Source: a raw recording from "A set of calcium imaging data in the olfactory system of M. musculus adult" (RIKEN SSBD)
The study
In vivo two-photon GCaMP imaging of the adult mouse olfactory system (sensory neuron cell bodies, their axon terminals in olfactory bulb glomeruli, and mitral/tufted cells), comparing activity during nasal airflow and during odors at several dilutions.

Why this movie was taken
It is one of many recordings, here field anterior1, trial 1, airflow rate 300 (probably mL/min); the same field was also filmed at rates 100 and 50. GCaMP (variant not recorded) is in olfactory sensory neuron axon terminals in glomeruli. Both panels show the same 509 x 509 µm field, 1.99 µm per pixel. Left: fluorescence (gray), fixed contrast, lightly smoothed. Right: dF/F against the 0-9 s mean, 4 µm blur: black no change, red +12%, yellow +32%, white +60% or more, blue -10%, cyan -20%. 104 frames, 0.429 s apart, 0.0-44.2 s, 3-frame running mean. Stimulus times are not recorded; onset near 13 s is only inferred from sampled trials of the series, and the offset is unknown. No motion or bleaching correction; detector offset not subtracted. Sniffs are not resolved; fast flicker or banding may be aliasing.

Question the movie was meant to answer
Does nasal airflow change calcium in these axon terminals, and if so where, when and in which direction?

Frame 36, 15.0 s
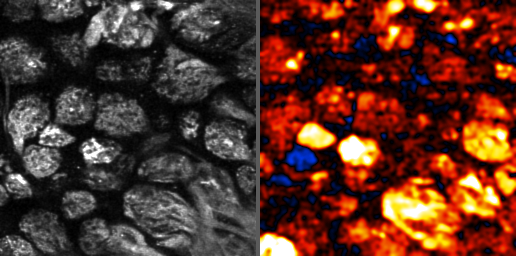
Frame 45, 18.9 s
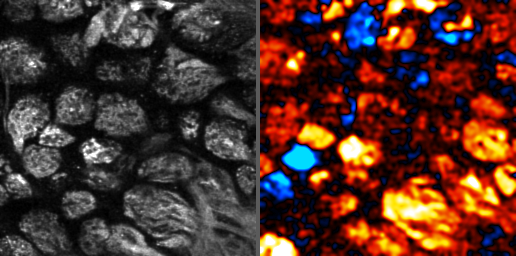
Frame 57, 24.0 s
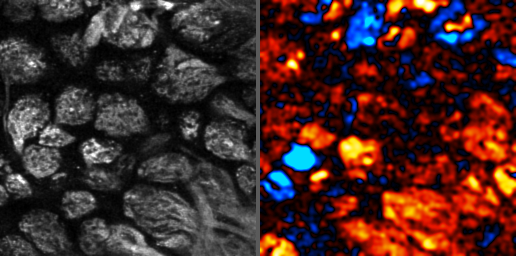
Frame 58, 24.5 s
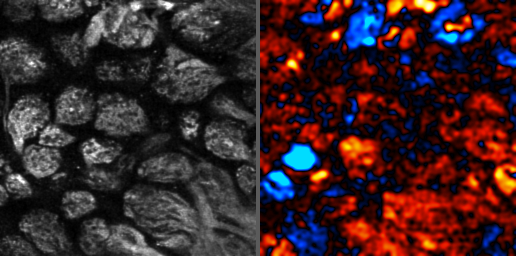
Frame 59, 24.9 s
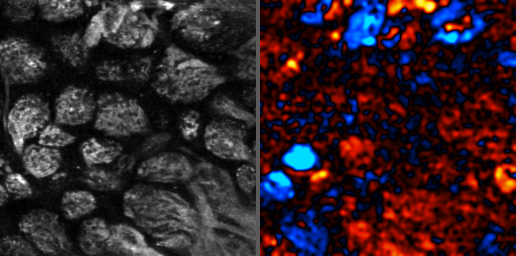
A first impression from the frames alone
Sustained whole-glomerulus calcium decrease beside excited neighbours during the inferred airflow. Terminal calcium falls across nearly the whole outline from about 15.0 s. It reaches the display floor (-20% or lower) by 17.2 s, stays there past the excitatory offset, and returns over several seconds to about -3% by 32.2 s. The adjacent small mid-field glomerulus rises at the same time. The drop fills the outline while sideways movement is only about 0.1 µm, and the notes say it repeats across trials. A loss this large means the terminals had ongoing calcium entry to lose. Established knowledge: presynaptic GABA-B and D2 inhibition can lower such calcium. Inference: either airflow reduces firing of one receptor population, or inhibition acts on its terminals. The background asks about direction, and this is the clearest downward response.

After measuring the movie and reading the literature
Airflow dims one smell glomerulus beside excited ones
At the time air is thought to start flowing through a mouse's nose, the smell-nerve endings in one spot of the olfactory bulb lose about a third of their calcium-sensor brightness for about ten seconds, and the same spot dims, less deeply, in gentler airflow when most neighbouring spots have already stopped responding; why it dims was not tested.

What was not tested comes first: no cell-body recording, drug, calcium-insensitive label, breathing trace or no-airflow trial exists in these files, so the cause is inference.

Sensory neurons sharing a receptor converge on one glomerulus, which therefore reports one receptor population. In this field most glomeruli brighten or stay flat when air presumably starts near 13 s; one bright round glomerulus dims. The dimming is real. With display gamma undone, its core loses 31% by 20-23.5 s (baseline SD 2%) and its whole outline 24%, the rim least. The first reader's -20% was the colour floor. It recovers over seconds, to about -5% raw by 32 s, though still -12% against quiet glomeruli.

It falls in 6 of 6 movies of this field, and is the only one of 45 regions below -10% in all six. That is one glomerulus, presumably in one mouse. Core losses are 31-41% at 300 and 15-17% at 100 and 50.

Could processing have produced it? Averaging over three frames blurs onset by about 0.4 s but cannot make a ten-second loss. Lateral movement is too small. Between movies, the glomerulus's texture differs more than it does at the trough, yet its brightness by only 3-4%, which argues against focus. Its texture does change during the drop at 300, and without a z-stack a local axial shift is not fully excluded.

'Beside excited neighbours' is probably coincidental. At 300, only this one of 16 non-excited regions within 90 um of an excited one falls in 3 of 3 movies. At 100 and 50 the nearest neighbours are within 9% of baseline while it stays down. Evidence against me: 1 to 3 of 45 regions remain excited above 10% at low flow, the drop doubles at 300, and in the single 50 movie it is still -15% at 30-32 s. I put reduced firing of the receptor population itself at 55%, from odor washout, flow or trace odor, and bulbar presynaptic inhibition at 35%.

One bottom-edge glomerulus reverses sign: sustained rise in 3 of 3 movies at 300, fall in 3 of 3 at lower flow.

The nearest paper opened, Zak et al. (PMC7335155), notes inhibitory odor responses in the same terminals. What is left as new is a sustained decrease at inferred airflow onset. The probable source, Iwata et al. 2017, whose Figure 1D the file name suggests, could not be opened. This is a new case of a known kind.

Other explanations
1. Bulbar presynaptic inhibition (GABA-B/D2), from neighbours or wider circuits: about 35%. For: overlaps excitation, deeper at 300, slow recovery; a slow aftermath of the brief low-flow excitation (5-7 of 45 regions above +20% at 13.7-15 s) or input from outside the field could sustain it. Against: 15 of 16 non-excited regions near excited ones are spared at 300; Zak et al. state GABA-B reduction is largely intraglomerular. A glomerulus-specific circuit, or spared neighbours simply having no tonic calcium to lose, is not excluded.
2. Focus shift or local tissue displacement: about 5%. Against: shift <=0.08 px in the main movie, <=0.1 px in all; a simulated 2-px shift costs <=8.7%; between-movie differences in T's texture (r 0.73, 300_2 and 300_3 against main) larger than the trough's (r 0.87) change its brightness by only -3 to +4%. For: T's texture does change at 300 (r 0.79-0.87, quiet glomeruli 0.97-0.98) and no z-stack exists.
3. Blood absorption or sensor pH: about 4%. Against: strongest-excited glomeruli do not dim. For: no calcium-insensitive channel.
4. Bleaching or display: about 1%. It recovers and is seen in the unfloored gray panel.

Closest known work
Nearest opened: PMC7335155 (Zak et al. 2020): calcium imaging of mouse sensory axon terminals and cell bodies; it says inhibitory responses are detected, more easily in glomeruli than in cell bodies. Same: decreases in this compartment. Differs: odors, not airflow. It cites Inagaki et al. 2020 (widespread inhibition in mouse sensory neurons in vivo; not returned by search) and Xu et al. 2020 (not openable).
Also opened: PMC13116878: basal glomerular activity in awake mice depends partly on sensory-neuron firing and nasal airflow and could allow graded decreases; clean air at 300 mL/min gave no significant overall change. Differs: slow ratio sensor, no fast airflow-evoked drop in the passages read.
PMC6597857 (opened): clean-air inhalation can suppress mitral and tufted cells. Differs: output cells.
PMC12506969 (opened): airflow discrimination; no sensory-terminal decrease in the passages read.
PMC5676773 (abstract only): odor inhibits basal firing of fly sensory neurons.
PMC6596515 (Wu et al. 2017, airflow patterns): could not be opened.
Left as new: a sustained decrease at an inferred airflow onset, in one glomerulus, across three flow rates.

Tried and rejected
- Sideways motion by registration and simulated shifts, and focus differences by comparing T between movies: neither reproduces the drop.
- Field-wide dimming or bleaching: division by three quiet glomeruli leaves the drop.
- 'Bright glomeruli fall': baseline brightness does not predict the change across 45 regions (Spearman -0.10, p=0.53 in the main movie).
- 'Suppression surrounds excited glomeruli': among non-excited regions, those nearer an excited one are higher, not lower (Spearman -0.38, p=0.02). Scattered light could add to this, so it is weak evidence.
- Two other regions also fall below -10% in 3 of 3 at 300 (96,29 and 15,185) but not in all low-flow movies. The first lies in the patchy top area, where movement is possible and its sign flips between movies.
- A check used the wrong alignment sign; replaced by a check.
- Three last searches were refused at the limit: washout, CO2-sensitive glomeruli and the source paper remain unsearched there.

